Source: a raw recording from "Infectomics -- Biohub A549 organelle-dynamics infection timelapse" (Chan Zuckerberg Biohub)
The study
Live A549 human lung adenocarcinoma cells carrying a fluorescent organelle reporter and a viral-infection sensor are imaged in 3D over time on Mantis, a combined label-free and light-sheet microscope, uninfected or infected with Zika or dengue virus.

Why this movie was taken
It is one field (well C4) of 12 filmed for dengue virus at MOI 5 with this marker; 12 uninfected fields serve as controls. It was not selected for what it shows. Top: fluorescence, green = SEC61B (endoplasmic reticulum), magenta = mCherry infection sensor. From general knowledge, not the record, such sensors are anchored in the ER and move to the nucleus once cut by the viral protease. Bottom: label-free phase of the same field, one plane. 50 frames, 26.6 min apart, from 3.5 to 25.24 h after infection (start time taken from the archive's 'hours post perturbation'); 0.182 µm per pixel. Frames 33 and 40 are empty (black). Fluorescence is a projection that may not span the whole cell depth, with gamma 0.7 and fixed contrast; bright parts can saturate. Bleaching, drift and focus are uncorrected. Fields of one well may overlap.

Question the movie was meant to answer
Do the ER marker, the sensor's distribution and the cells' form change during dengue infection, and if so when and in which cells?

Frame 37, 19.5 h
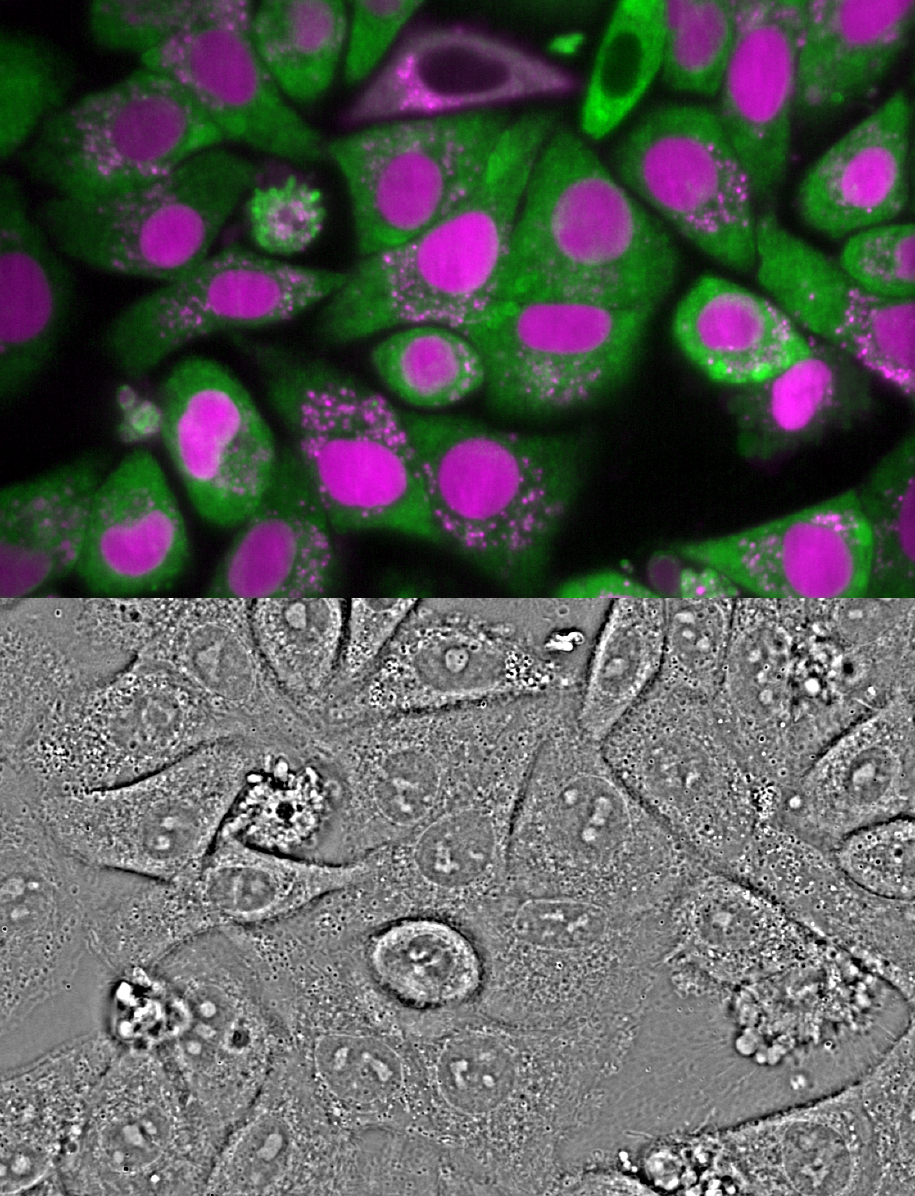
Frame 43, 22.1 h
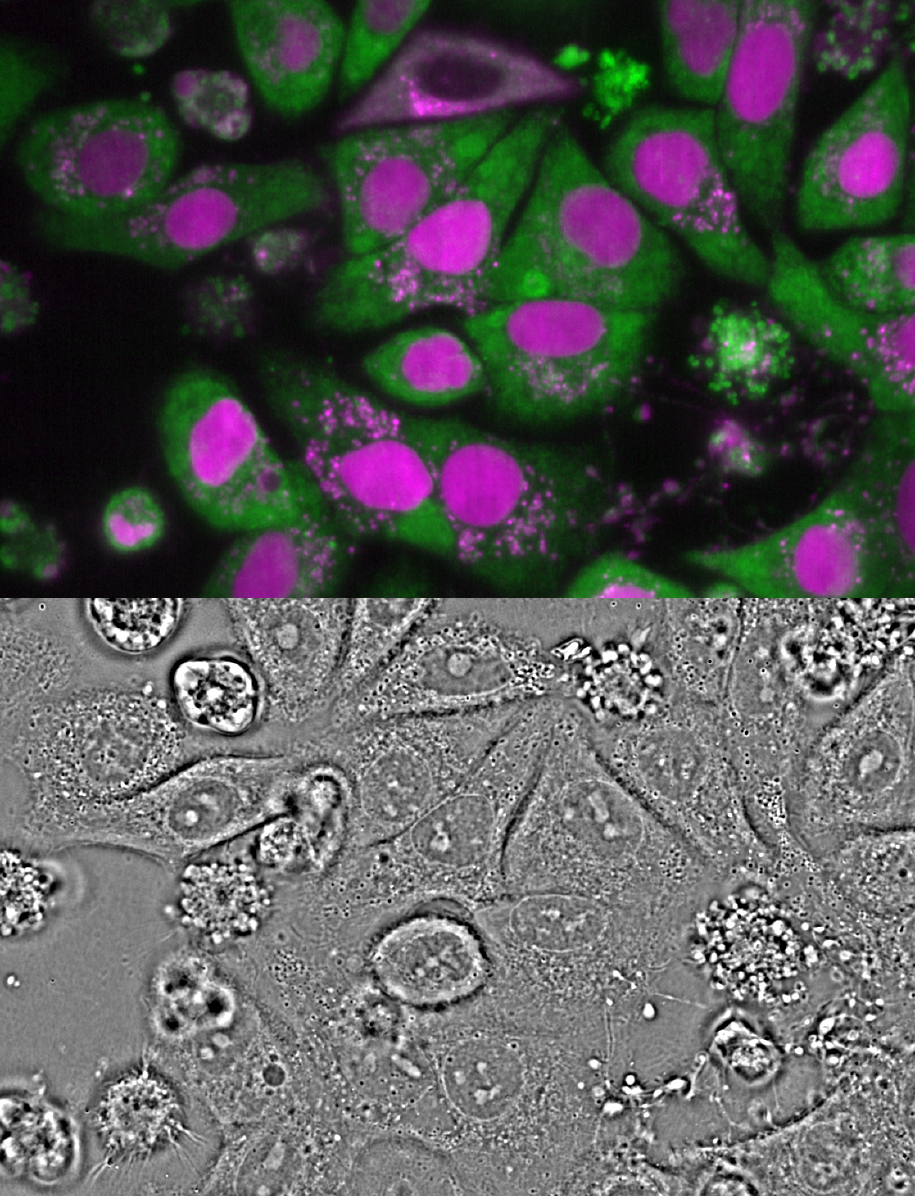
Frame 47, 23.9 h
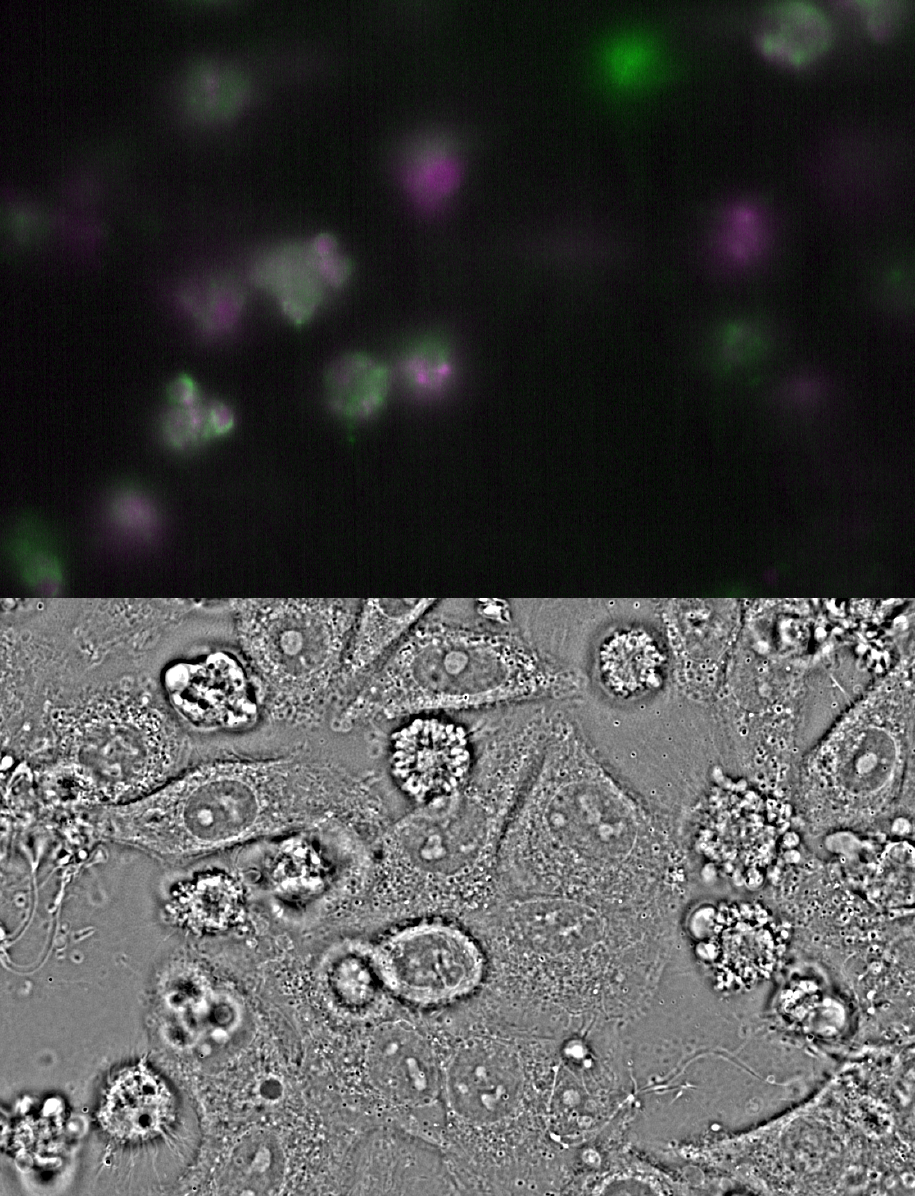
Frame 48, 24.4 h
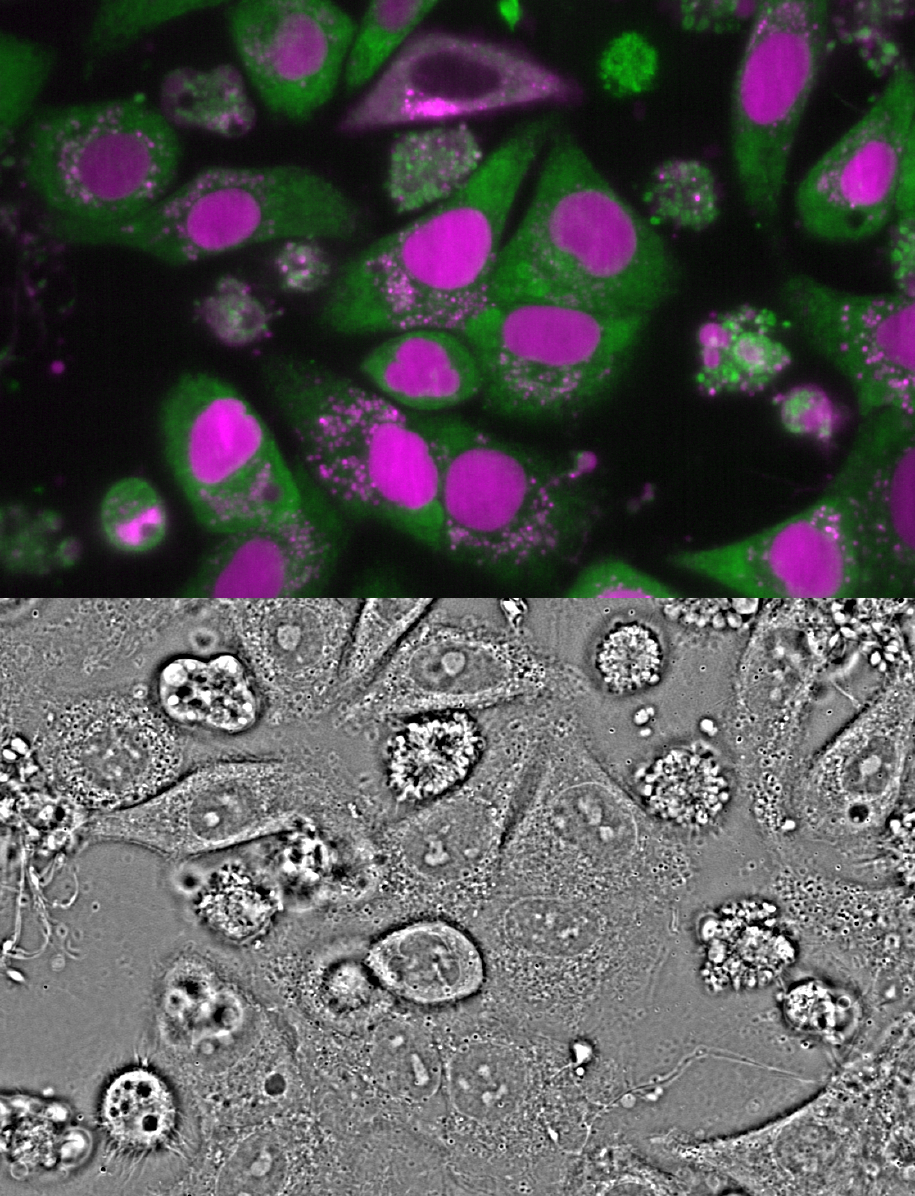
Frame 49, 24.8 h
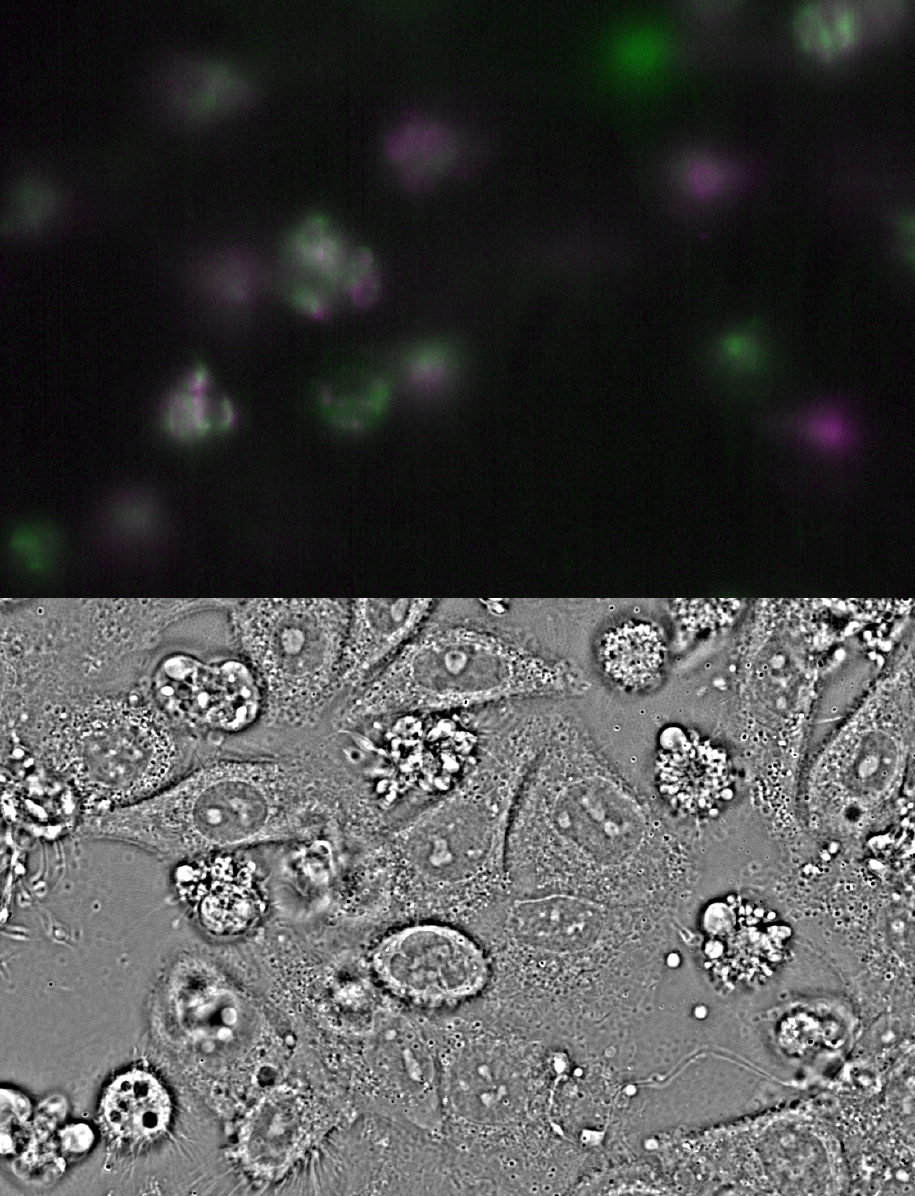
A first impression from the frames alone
A compact, rounded SEC61B-rich body appears late in attached responders and persists. Seen: from about 19.0-19.9 h a smooth, rounded SEC61B-bright body, roughly a third of a nuclear diameter across, sits between these two nuclei. It is visible at 21.2, 22.1, 22.6, 23.0 and 25.2 h, and I find no equivalent there before about 18 h. It holds little mCherry. The notes conclude that attached cells show no lasting ER reorganisation, so a stable SEC61B-dense body is an exception. Known: in other work flaviviruses induce ER-derived convoluted membranes, and overexpressed ER membrane proteins can stack into whorls. Inference: it could be either of these, an engulfed ER-rich bleb from a dead neighbour, or a thick cell edge folded between the two cells. Its appearance just as neighbours begin to die makes engulfment a serious option.

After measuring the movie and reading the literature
Dense ER bodies seen in four dengue-exposed cells
About 19 hours after dengue virus was added, four of roughly nineteen still-attached cells in one field came to hold smooth, compact bodies of concentrated endoplasmic reticulum a few micrometres wide, resembling the virus-associated clusters already published, although no viral protein was tested here.

What is missing comes first: no viral stain, EM or z-stack is available, so it is untested whether these bodies are viral membranes.

Dengue virus rebuilds the endoplasmic reticulum (ER), and the question was whether one bright SEC61B body is part of that. The body exists. It is faint at 18.6 h, clear at 19.0 h and present at 25.2 h, reaching 2.3-2.6 times the local ER signal and 4.4-4.6 um across, without saturation. It lies inside the triangular cell, close to but not on the contact with its neighbour. Its form changes: sometimes the rim looks brighter, though the measured profile shows this clearly only at frame 43, and one body alternates with two.

Four of about nineteen attached cells in this field hold such bodies. In one, a broad patch of the cell's own ER becomes compact between 18 and 25 h. In 6 of 8 frames measured for the main body the granular phase texture is missing there; in 2 of 8 it is ordinary. mCherry is at or below the cytoplasm median in 8 of 8. Dead cells are coarse in phase, which speaks against an engulfed bleb.

I then scored candidates with labels hidden. Nine of 36 late dengue candidates were definite bodies, against 0 of 15 in two uninfected fields. Six of the nine came from the main movie and one from each other dengue movie, including a well without the sensor. None of 32 early dengue candidates was definite, against 5 of 16 late ones in the same sheet. I had seen some crops before, candidates are not independent, and the controls come from one well. Cruder automatic counts did not separate the groups clearly. The result is therefore a late occurrence in a minority of dengue-exposed cells, mainly in one field, and not a general feature of infection.

Could the data form have produced it? A projection can make a fold or overlapping process look like a body, and two bodies look like one. Round outlines inside visible boundaries make this less likely but only the z-stack would settle it. Background fading raises the contrast ratio late, but does not create the body.

The likeliest cause, by inference, is virus-associated ER clustering (about 60%). The nearest paper opened, PMC10754076, shows ER clusters in Zika-infected cells from about 16 h that grow, merge and hold viral proteins, and says dengue is alike. It also says division was hardly seen, which our alternation of one and two bodies does not clearly match. ER whorls of up to 5 um under stress (PMC8026990) are the main rival. What is left as new is small: this case in A549 cells with SEC61B, and the smooth label-free appearance.

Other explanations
1. ER whorl from ER stress (about 18%). For: Sec61b-positive rings up to 5 um in stressed cells match the size and occasional rim. Against: rim clear in the profile at only one frame; no stress marker.
2. Thick fold, overlapping cell or local thickening in projection (about 9%). For: projection only; bodies often lie by a boundary or nucleus. Against: rounded outline inside a visible boundary, no phase ridge. Needs the z-stack.
3. Organised smooth ER caused by the tagged SEC61B itself (about 7%). For: tagged ER marker. Against: 0 of 15 candidates in two uninfected fields of similar or greater brightness, though from one well.
4. Engulfed bleb from a dead neighbour (about 5%). For: deaths at similar hours. Against: dead cells are coarse in phase, the body mostly smooth; it appears faintly in place, and another body forms by compaction of a broad ER patch.
5. Bleaching, saturation or focus alone (about 1%): no saturation, seen in about ten frames.

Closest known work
PMC10754076 (opened in passages): nearest. Live ER imaging of ZIKV-infected HeLa cells: clusters arise at several sites from about 16 h, grow, merge and converge by the nucleus; contain viral NS proteins; EM shows vesicle packets and convoluted membranes; DENV said to behave alike (supplementary figure, not seen). Same: ER marker, timing, growth. Different: cell line, marker, mostly ZIKV. Left as new: only the A549/SEC61B case in dengue and the label-free smoothness of the bodies.
PMC8540793 (opened in passages): large NS4B-rich, dsRNA-free bodies in DENV-infected Huh7.5 cells, identified as convoluted membranes by earlier CLEM, size dynamic in live imaging. Different: fixed cells, two days, no SEC61B.
PMC9640912 (opened in passages): live DENV protease reporter with ER marker, U2OS; nuclear sensor from about 8 h, perinuclear ER signal rises. No compact bodies in the passages read.
PMC8026990 (opened in passages): Sec61b-positive ER whorls up to 5 um under drug-induced ER stress; cites herpes virus whorls.
Not opened, abstracts only: PMC7708840 and PMC3366941.

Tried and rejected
Bright-patch detector: mask removed most live area and counts did not separate groups. Isotropic peak detector: swamped by ER texture, 37-101 peaks per frame. Ratio plus phase smoothness: late counts 3.1-4.7 per frame in dengue against 2.0-2.8 in controls at ratio>1.4; at >1.6, 0.40-2.13 against 0.88-1.06, so overlapping. Roundness and persistence filter: 25, 13, 4, 15 recurring detections late in dengue against 2, 0, but designed after seeing the bodies, counting detections and not cells. Rim profile: clear only at frame 43. Earlier wording that four other cells had bodies: corrected to three.

